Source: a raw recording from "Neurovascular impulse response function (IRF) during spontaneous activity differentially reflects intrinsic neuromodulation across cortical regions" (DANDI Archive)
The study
The authors use widefield imaging of dorsal cortex in awake, head-fixed mice to ask whether the coupling between spontaneous neuronal activity and haemodynamics depends on neuromodulation. Some mice were recorded before and after noradrenergic receptor blockade.

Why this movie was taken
It is one of many spontaneous-activity recordings, not chosen for what it shows, and may be uneventful. This female Thy1-jRGECO1a mouse with an implanted cannula was filmed 60 to 70 min after injection of the blockers; no stimulus is given. The window covers one hemisphere, anterior up (possibly rotated or mirrored). Left: population neuronal calcium (jRGECO1a), -8.2 to +15.6% dF/F. Right: total haemoglobin (blood volume), -5.0 to +5.0 uM; dilating vessels brighten. Both show change from each pixel's clip median, so grey is not zero signal. Single cells are not resolved. The clip is 54 s of a longer recording, 0.3 s per frame; every second haemoglobin frame is interpolated. Images are smoothed and masked; fluorescence is corrected for haemoglobin absorption, but vessel artefacts can remain. Spatial scale is not recorded. Whisking and body movement rise at about 16-20 s; pupil diameter is about 15-17% of eye diameter until 20 s, then about 10-13%. The metadata list GRAB_NE, but no norepinephrine panel is shown.

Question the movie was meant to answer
Under noradrenergic blockade, how do cortical calcium and blood volume vary in space and time, and how are they related to each other and to arousal?

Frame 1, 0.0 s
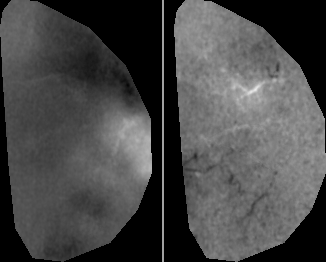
The dorsal cortex of one hemisphere is an active sheet of neurons fed by pial arteries, which dive in as arterioles and drain into surface veins. jRGECO1a, driven by Thy1 mainly in pyramidal neurons, sums spiking and dendritic calcium over many cells. Total haemoglobin reports local blood volume. In other work, active neurons and their partners release dilators that relax arteriolar smooth muscle, so blood volume rises a second or so after calcium. Locus coeruleus noradrenaline both alters neuronal excitability and constricts vessels through adrenergic receptors. With those receptors blocked, the recording asks how much of the coupling to activity and arousal remains.

At this moment activity is regional rather than global: a lateral patch, perhaps sensory cortex, is well above its clip median, while adjacent anterolateral cortex is below it. Blood volume is mostly near median, but a branched surface vessel, probably a pial artery, carries excess haemoglobin with a faint halo in nearby tissue, suggesting dilation. Thin posterior vessels are below their median. The calcium patch has no matching blood-volume rise, which could reflect haemodynamic delay or weak local coupling; one frame cannot separate these. The mouse is still. Its pupil, about 15 to 16% of eye diameter, is small in absolute terms but above this recording's median of 11%, so this is probably quiet rest rather than its lowest arousal. Adrenergic blockers may also act on the iris, and even without drugs the pupil can dissociate from locus coeruleus firing (PMC7963470).

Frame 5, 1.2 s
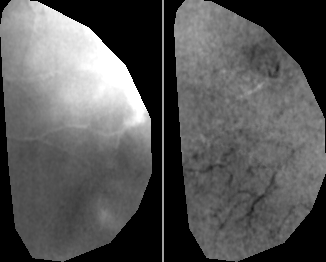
Anterior cortex has gone from quiet to strongly active: frontal and lateral populations fire together while posterior cortex stays near its median. The lateral patch intensified at 0.3 s and its active focus then moved anteriorly along the lateral margin. Between 0.9 and 1.2 s jRGECO1a rose across almost the whole anterior half, reaching the top of the scale anterolaterally, where calcium had been lowest. Recruitment of so much tissue within one frame interval points to fast synaptic spread through corticocortical or thalamocortical connections, perhaps a slow-wave-like switch from a silent to an active state, which is common at low arousal.

Blood volume has not followed, as expected so soon after the surge. The pial artery is instead losing its excess haemoglobin, posterior vessels have fallen further, and a small anterolateral area has dipped, possibly a delayed response to the earlier quiet. The first lateral patch shows no blood-volume rise after about a second, but that is within a normal haemodynamic delay, so it says nothing yet about the strength of local coupling.

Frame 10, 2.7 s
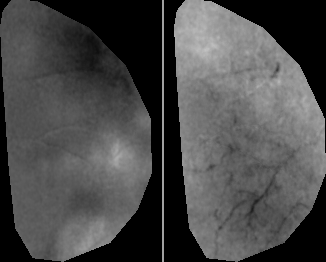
The anterior surge ends almost as fast as it began, and blood volume now rises behind it. By 1.5 s jRGECO1a is back near its median across frontal cortex, so most firing must have stopped nearly together. A second, patchier wave follows: it lights the lateral margin and frontal cortex at 1.8 s, peaks laterally at 2.1 s and shrinks to a central patch by 2.4 s. Anterolateral neurons are now well below their median, while new foci appear in lateral and posterior cortex. This alternation fits population up and down states, with silence probably imposed by inhibition and adaptation currents.

Haemoglobin climbs across anterior cortex and fills the anterolateral dip 1 to 1.5 s after the surge, as expected if arterioles dilate after activity despite the blockade. The match is regional, not exact: calcium peaked anterolaterally, but blood volume is highest frontomedially. One reason may be that dilation spreads along arteries through endothelial gap junctions (PMC12337775). Lateral cortex, active at 0 to 0.3 s and again at 2.1 s, is still close to or below its median blood volume. Paired light-dark vessel edges at 1.8 s suggest slight brain motion, not diameter change.

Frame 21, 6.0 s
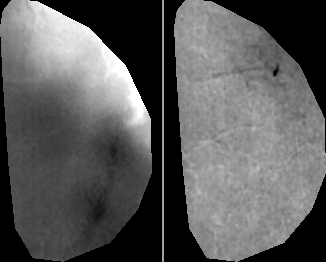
Cortex keeps switching between regional firing and near silence roughly every 1 to 1.5 s, which fits slow up and down states at low arousal. The lateral and posterior foci join a diagonal mid-cortical band at 3.3 s. By 3.9 s anterolateral jRGECO1a has dropped far below its median, then surges at 4.8 s, collapses by 5.4 s and surges again across anterior cortex at 6.0 s. The lateral and posterior sites active earlier are now low, so the cycle does not recruit every region equally. The sharpest calcium edges follow vessels, so the anterolateral extremes are probably exaggerated by vessel or motion effects.

Blood volume integrates these bursts. Anterior haemoglobin stays raised through about 4.8 s, then returns to its median, while posterior vessels refill. At 6.0 s anterolateral blood volume dips beneath intense calcium, plausibly a delayed echo of the 3.9 s silence. The 4.8 s surge has no clear vascular response yet, though 1.2 s may be too soon.

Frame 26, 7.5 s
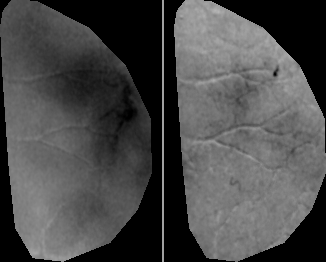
Firing is breaking from one broad anterior surge into smaller bursts that move around the cortex. Anterior jRGECO1a stays high to 6.3 s and collapses by 6.6 s, when a compact lateral population fires on its own. Activity then appears along the lateral margin at 6.9 s and at the posterolateral edge at 7.2 s. By 7.5 s central and anterolateral neurons are well below their median while posteromedial cortex is modestly raised. This could be a travelling slow wave or separate regions switching in turn; 0.3 s sampling cannot decide. The branching shape of the deepest anterolateral low suggests vessel contamination adds to real silence.

Anterolateral haemoglobin recovers and anterior blood volume rises slightly, about 1.5 s after the 6.0 s surge, again compatible with delayed dilation. A patch behind the anterior vessel instead keeps losing blood: it has been draining since about 4.5 s and drops below its median at 6.6 s. Its neurons were mostly quiet from 3.6 to 5.4 s, so loss of their dilator drive is a plausible cause. The paired vessel edges, strongest at 7.2 s and also present in calcium, indicate slight brain motion rather than vasomotion.

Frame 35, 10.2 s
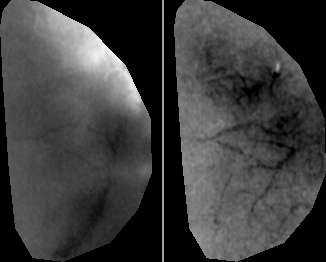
Cortical vessels are losing blood over a wide territory while new firing builds ahead of them. The loss in the patch behind the anterior vessel deepens, reaching about 4 uM below its median, and spreads through anterolateral cortex and along the mid-cortical and posterior branches. By 10.2 s these branches are evenly low, without the paired edges of motion, so this is probably real narrowing or emptying; most of the window is below its median. The core overlies neurons that stay quiet through most of 7.5 to 9.9 s, so withdrawal of neuronally driven dilators could explain it without adrenergic constriction. Spontaneous vasomotion could too, since the loss extends beyond the quiet area.

Firing is not sustained. Anterior neurons fire at 8.4 s, subside by 8.7 s and rebuild frontolaterally at 9.3 to 9.6 s. At 9.9 s almost the whole window falls silent together, the deepest mean calcium low so far, and 0.3 s later the frontal and anterolateral margin fires again. A posterolateral population fires only briefly at 9.0 to 9.3 s. So broad a silence and so quick a return fit a shared down state rather than a slow spread. Calcium and blood volume now oppose each other anterolaterally, as a slow vascular lag would produce.

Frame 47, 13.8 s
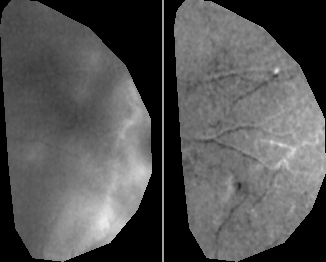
Cortical vessels refill while neurons keep switching between firing and silence. Haemoglobin bottoms out around 10.8 to 11.4 s, about 1.5 to 2 s after the frontal firing resumed. Frontal and anterolateral tissue is back near its median by 12.6 s, whereas mid-anterior and lateral tissue is still about 1.7 uM low and recovers by 13.2 to 13.8 s. The main lateral artery changes fastest: it is deeply emptied at 12.0 s, passes its median at 13.2 s and is clearly dilated by 13.8 s, roughly 2 s after strong lateral firing at 11.4 to 12.0 s. Delayed arteriolar dilation fits that order, but the rebound spans many regions, so a slow vasomotor cycle remains possible. Paired edges on other branches indicate slight motion.

Frontal firing peaks at 10.5 s and fades by 11.1 s, as a posterolateral population joins from 10.8 s and the lateral margin fires from 11.1 s. A mid-cortical patch follows at 12.3 to 12.6 s while anterior cortex falls deeply quiet. At 13.2 s anterior and posterolateral populations fire together across a quiet band, which argues against a single travelling wave and suggests shared long-range or thalamic input. Anterior activity collapses by 13.8 s; posterior activity outlasts it.

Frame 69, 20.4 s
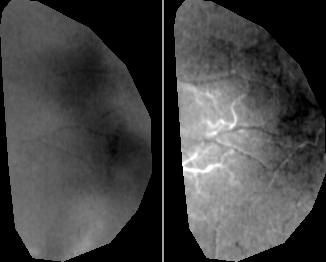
Movement recruits the clip's broadest and longest firing so far, and the medial arteries dilate behind it. Until 16.5 s anterior and lateral neurons still switch, firing at 15.6 to 15.9 s and at 16.5 s with silences at 15.3 and 16.2 s. Then calcium rises across the window from 17.1 s and the switching stops. A medial mid-cortical population, possibly limb or trunk sensorimotor cortex, stays about 11% above its median from 17.4 to 18.9 s, while a posterolateral population, perhaps visual, fires with it and outlasts it. A steady active state of this kind is expected when movement raises arousal; with adrenergic receptors blocked, acetylcholine or thalamic drive may supply it.

The lateral arterial tree, filling at 13.8 s, is widely dilated from 14.4 to 16.8 s, about 1 to 3 s after lateral and posterolateral firing, and is nearly back to median by 18.3 s. Vessels entering from the midline, probably anterior cerebral branches, begin filling at about 18.0 s, within a second of the medial firing, and are widely dilated by 20.4 s. The posterolateral artery does not follow: it returns to its median by 19.2 s and stays there despite more than 2 s of firing over its territory. Anterolateral tissue loses blood after its quiet from about 18.6 s. These opposite changes argue against uniform arousal-driven constriction and show that coupling differs between regions.

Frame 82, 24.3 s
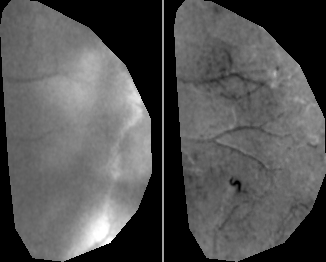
Cortex stays quiet for about two seconds after movement, then returns to regional on-off firing, while the medial arteries relax back from their dilation. From 20.4 to 22.5 s calcium changes little from frame to frame and averages below its median, with a deep lateral low at 21.0 s. Weak lateral patches appear at 21.9 to 22.2 s, and by 23.1 s mid-anterior, lateral and posterolateral populations are active; lateral firing is strong at 23.4 s and the posterolateral focus peaks at 24.3 s. Fine branched extremes laterally are probably vessel residue on top of real changes. The pupil has shrunk to about 12 to 13%, but the switching looks much like that before movement, when the pupil was wider, so pupil size does not predict it here.

The medial arteries stay wide until about 21.6 s and are nearly back to median by 23.7 s, while one coiled posterior segment drops below it, probably a small artery constricting. Anterolateral blood loss deepens until about 22.2 s, following the long quiet, then recovers from the lateral side. Recovery by 23.1 s is early for the new firing alone, so vasomotion may help. The mid-cortical fork darkens with its surrounding territory, compatible with passive venous drainage.

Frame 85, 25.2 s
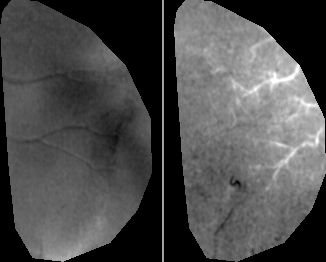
Firing sweeps the lateral half of cortex and shuts off, while the arteries supplying it dilate. At 24.6 s jRGECO1a surges along the anterolateral margin and in a compact lateral population as medial mid-cortex falls quiet. By 24.9 s only a moderate central patch remains, and by 25.2 s anterior and lateral neurons are below their median, with modest activity left posteriorly. This looks like another rapid up-to-down switch.

Several arterial trees entering from the lateral margin, probably middle cerebral branches, pass through their median around 24.6 s and are strongly filled by 25.2 s, with anterior tissue rising too. They had been refilling since about 23.4 to 24.0 s, before the 24.6 s surge, so that surge cannot have started the dilation. The 23.1 to 23.7 s lateral firing, 1.5 to 2 s before, is a better trigger, perhaps with vasomotion. The mid-cortical fork only returns toward its median, again behaving like a vein. Posterior cortex and its coiled vessel remain low despite the 24.3 s posterolateral burst, though 0.9 s may be too soon.

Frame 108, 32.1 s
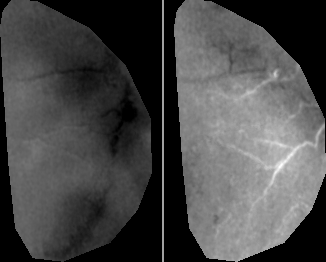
The lateral arteries complete a large dilation and relax unevenly, as a second bout of firing keeps the lateral territory filled. They are widest from about 25.8 to 27.6 s, 1 to 3 s after the 24.6 s surge, so that surge probably added to the filling already under way. By 27.6 s haemoglobin is raised over almost nine tenths of the window. Posterior cortex and its coiled vessel recover too, 2 to 3 s after the posterolateral burst, but such breadth also allows for vasomotion. The mid-cortical fork gains far less than the arteries and at much the same time, so its weak distension, more than its timing, suggests a vein; its bright edge at 28.8 s is partly motion.

Neurons form a mid-cortical band at 27.6 s, then fire in repeated bursts: posterolateral cortex is strongly active at 28.2, 29.1 and 30.0 s, the lateral population from 28.8 to 29.7 s, and medial mid-cortex at 30.0 to 30.3 s. A weaker diagonal band remains at 30.9 s, and from 31.5 s lateral and posterolateral jRGECO1a is deeply low, with vessel residue exaggerating the lateral minimum. Lateral arteries and tissue remain full, while anterior tissue and its draining vessels lose blood after sustained anterior quiet. Regional coupling with a lag of roughly 2 to 3 s therefore persists under blockade.

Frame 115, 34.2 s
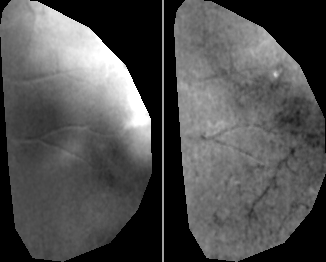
The lateral arteries give up their dilation while anterior neurons start a new pair of bursts. The main lateral tree is still full at 32.4 s, fades by 33.0 s and is below its median by 33.6 s. That follows the deep lateral and posterolateral silence from 31.5 to about 33.6 s, so loss of activity-driven dilators probably lets smooth-muscle tone return without needing adrenergic constriction. A vasomotor cycle could add to it. The mid-cortical fork darkens only at 33.9 to 34.2 s, after the arteries, as a vein should, though paired edges suggest some motion.

A compact frontolateral population fires from 32.7 to 33.3 s and is nearly silent by 33.6 s. Firing then reappears along the lateral margin and engulfs anterior and anterolateral cortex by 34.2 s. Anterolateral blood volume is low beneath this surge, again an echo of earlier silence, while frontolateral tissue and its artery have begun to fill from about 33.9 s, roughly 1.2 s after the first burst began.

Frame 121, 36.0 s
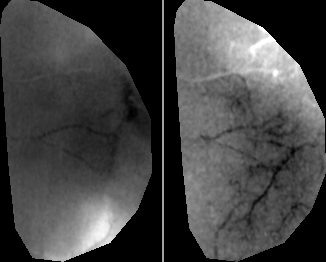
Neighbouring vascular territories now move in opposite directions, as expected if each responds to its own recent neuronal history. A frontolateral surface vessel, probably a pial artery, was already filling as the 34.2 s surge arrived, so the 32.7 to 33.3 s burst must have started it; with that surge added, the artery and its surrounding tissue are widely dilated by 36.0 s. The transverse anterior vessel fills later, from about 34.8 s, consistent with venous drainage. Meanwhile the lateral and posterior trees empty further, probably still reflecting the 31.5 to 33.6 s silence; the fork is now evenly low, so its loss is real and not mainly motion. Shared vasomotion would not by itself explain this divergence.

Firing shrinks to frontolateral cortex at 34.5 s, moves to the lateral margin by 35.1 s, and returns anteriorly at 35.4 s while posterolateral neurons fall silent. The pattern then flips within 0.3 s: posterolateral jRGECO1a surges over still-low blood volume as anterior activity fades. Vessel residue probably deepens the anterolateral low at 36.0 s.

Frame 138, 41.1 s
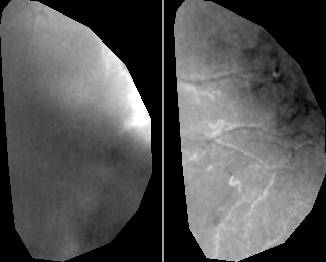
Blood volume replays the recent firing map, so lateral arteries dilate over cortex that has already gone quiet. The posterolateral burst pauses at 36.9 s, when anterolateral and lateral neurons fire, and at 37.2 s anterior, anterolateral and posterolateral populations fire together across a quiet mid-cortical band. That firing subsides by 37.8 s. The lateral tree passes its median just before 37.8 s and is widest at 38.7 to 39.6 s, about 2 s after these bursts; the posterolateral artery dilates with it, also following the 35.7 to 36.6 s burst. Posterolateral jRGECO1a is deeply low by then, so dilation outlasts its probable trigger. The coiled posterior vessel, low until 38.4 s, also fills, supporting its arterial identity.

Anterolateral silence from 38.1 to 40.5 s, probably deepened by vessel residue, is followed by local blood loss. By 41.1 s an intense anterolateral surge sits over that low. Medial arteries fill meanwhile, about 2.7 s after modest medial activity at 38.4 s, which itself follows a slight movement, or through vasomotion. The mid-cortical fork is only recovering toward its median at 38.4 s, its bright edge there being mostly motion, and is fullest near 41 s, after the lateral arteries.

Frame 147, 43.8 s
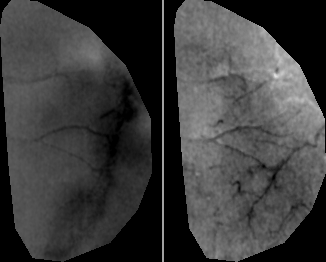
Neurons fire in sequence along the lateral cortex and then fall silent within about half a second, while blood volume swaps between anterior and posterior territories. Anterolateral jRGECO1a eases at 41.4 s, surges again at 42.0 s, then gives way to a narrow lateral strip and a posterolateral focus from 42.6 s. Frontal neurons join at 43.2 s and peak at 43.5 s, as the lateral strip shuts off; by 43.8 s the strip is deeply low and only a weak frontolateral patch remains. This order suggests backward then frontal spread, though separate switching is possible. The strip does not simply trace the lateral artery, so neurons probably contribute, but its jagged branches and the fork's imprint indicate vessel residue.

The anterolateral margin refills by 43.8 s, about 2.7 s after its surge began. The lateral artery instead empties, following the earlier lateral and posterolateral silence, and is lowest at about 42.6 s before starting to recover; the coiled posterior artery is still emptying at 43.8 s despite the newer firing near it. The fork darkens after the lateral tree, again favouring venous drainage, although paired edges at 42.6 to 43.2 s indicate motion. Delayed regional coupling still fits, with vasomotion a possible contributor.

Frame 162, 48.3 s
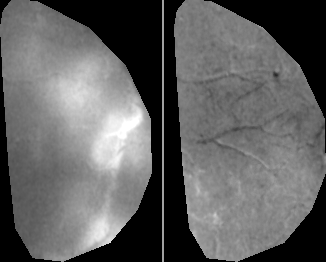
Neurons recover from near-synchronous silence through two rounds of regional firing, while blood volume loses its anterior-posterior contrast. Lateral and posterolateral jRGECO1a stays low to 44.7 s; the anterolateral margin fires by 45.3 s, and anterior and lateral populations by 46.2 s. Only a compact lateral group remains at 46.8 s. Anterior, lateral and posterolateral foci return by 47.7 s, most of the cortex drops silent again at 48.0 s, and 0.3 s later mid-anterior, lateral and posterolateral neurons surge together. Separate foci switched in one step favour shared input over one travelling wave. The same lateral branches look dark in silence and bright in the surge, so vessel pixels probably exaggerate real neuronal changes.

Anterolateral filling is strongest near 44.4 s, about 2.4 s after the 42.0 s surge, and fades by 46.8 s after the silence. The lateral artery regains most of its loss by 45.0 s, about 2.4 s after the 42.6 to 43.2 s lateral and posterolateral firing, but only back to just below its median. The posterolateral artery recovers more slowly, and the coiled vessel stays low until after 45.3 s. These bursts thus ended the emptying without producing an overshoot. The lateral tree dips slightly, then refills from about 46.5 s and reaches its median by 48.3 s, after the 46.2 to 46.8 s firing.

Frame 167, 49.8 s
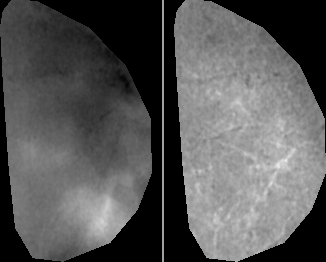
The cortex breaks its broad surge into regional bursts, and arteries now dilate over the sites that fired. Mid-anterior jRGECO1a falls within 0.3 s of the 48.3 s surge, while lateral and posterolateral populations keep firing. A wider medial and mid-anterior population rises again by 49.2 s, just as the anterolateral margin becomes deeply quiet, then shuts off between 49.5 and 49.8 s. Posterolateral firing persists, so silence is regional; local inhibition and adaptation probably end each burst at different times. The jagged anterolateral low may include vessel residue.

The lateral artery climbs from its median at 48.3 s to more than 3 uM above it by 49.8 s, with lateral tissue and small mid-anterior vessels filling too. Its refilling began before the 48.3 s surge, so earlier lateral firing at 46.2 to 46.8 s probably started it; the steeper rise 1 to 1.5 s after the surge suggests that firing added to it. Frontal blood volume changes little meanwhile. That regional match favours activity-driven dilation over shared vasomotion alone.

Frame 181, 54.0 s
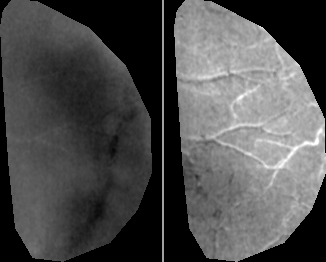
Cortical neurons keep bursting in changing places until the last frame, when most fall quiet together, while arteries dilated by earlier bursts remain wide. Mid-anterior and lateral cortex surge at 50.1 s, and by 51.3 s the posterolateral population reaches the top of the scale, with anterior cortex raised at 51.6 s. The posterolateral focus is deeply low by 52.5 s, but the lateral margin fires intensely at 52.2 s and the anterolateral and frontal margin at 52.8 to 53.1 s. Calcium is low over most of the window at 54.0 s, with a jagged lateral minimum that probably includes vessel residue; one frame cannot show whether this silence lasts.

Mid-anterior arteries are widest at about 52.2 to 52.8 s, 2 to 3 s after the 50.1 s surge, then narrow. The lateral tree stays full. The mid-cortical fork is fullest near 52 s with its surrounding tissue and has begun to empty by 54.0 s; its bright lines then are paired edges of motion. The transverse anterior vessel is still rising.

The posterolateral artery fills by 52.2 s after repeated firing from 48.3 to 49.8 s and eases by 54.0 s as posteromedial tissue loses blood. The 51.3 s burst may have prolonged it, but the clip ends only 2.7 s later. Under blockade, regional firing often predicts blood volume 1 to 3 s later, but imperfectly; vasomotion or blood redistribution may explain the exceptions.

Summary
Cortical neurons switch between regional firing and near silence, and pial arteries follow each region's recent activity. Thy1-driven jRGECO1a reports population firing, mainly in pyramidal cells. Activity probably releases dilators onto arteriolar smooth muscle, and silence withdraws them.

From 0 to 17 s, bursts alternate every 1 to 1.5 s at times, most strongly anterolaterally, with a near-global silence at 9.9 s. Blood volume falls over most of the window by about 11 s, then recovers. With movement, switching gives way to sustained medial and posterolateral firing from 17.4 to 18.9 s; medial arteries dilate from 18 s and are wide by 20.4 s. After a quiet interval to about 22.5 s, switching returns. Lateral arteries dilate at 25 to 28 s, empty by 33.6 s and refill by 39 s. At 41.1 s intense anterolateral firing overlies low blood volume left by earlier silence. By 54.0 s calcium is broadly low while lateral arteries remain full. Blood volume swings with a period of about 11 s, but at different phases in different regions. The mid-cortical fork distends weakly and on average lags the main arteries by 0.6 to 0.9 s, as does the tissue beside it, so it is probably a vein.

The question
The movie answers partly. Under blockade, calcium changes within 0.3 s and regionally, whereas blood volume follows the same region most closely about 2 s later (r about 0.4 on average). Smoothing each region's calcium with a 1 to 2 s response tracks its own blood volume above chance in most regions (r about 0.5 to 0.8 there), much better than other regions' calcium does. This does not hold frontomedially or posteromedially. The frames at 25.2, 41.1 and 54.0 s show why same-moment maps can oppose each other. A similar positive lag, 2 to 3 s, appears in clips from two other blocked mice. Vasomotion, vessel residue and slight motion (7.2 and 54.0 s) complicate matching.

Arousal is only suggestive. The one clear movement bout brought regional dilation, and the wide anterior and lateral fall after it (22.2 s) was no broader than the 11 s fall without movement. Pupil size did not predict the switching. This mouse's pre-injection clip has smaller blood-volume swings, no 11 s rhythm and no clear 2 s coupling, but it also moved often and had a larger pupil, so the comparison cannot isolate noradrenaline.

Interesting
1. Neighbouring arterial territories move oppositely (36.0 and 41.1 s) within a slow 11 s rhythm. Local firing may drive it, or vasomotion may be paced by firing; dilation spreading through arterial endothelial gap junctions (PMC12337775) would blur the match. I am fairly confident of the pattern, less of the cause. Local optogenetic silencing, with two-photon diameter in adjacent arteries, would show whether the rhythm survives without local firing.

2. Movement-linked firing dilated medial arteries, but not the posterolateral one, although both territories fired for about 2 s (17.4 to 19.8 s). The posterolateral artery had just relaxed from a dilation, so vasomotor phase, or constrictors such as neuropeptide Y, may have held it. Confidence is low from one event. Repeated identical stimulation at different vasomotor phases, with interneuron imaging, would test it.

3. On-off switching and large slow blood-volume swings in a still mouse may mean drowsiness or NREM sleep rather than receptor blockade itself. In untreated head-fixed mice, NREM enlarges haemoglobin oscillations and raises the peak neural-haemodynamic correlation from 0.24 to 0.44 (PMC7758068). Switching stopped during movement despite blockade, so acetylcholine or thalamic input could suffice to desynchronise cortex, unless blockade was incomplete. Confidence is low to moderate. Electrophysiology with muscle tone, and clips matched for state before and after blockade, would separate the two.

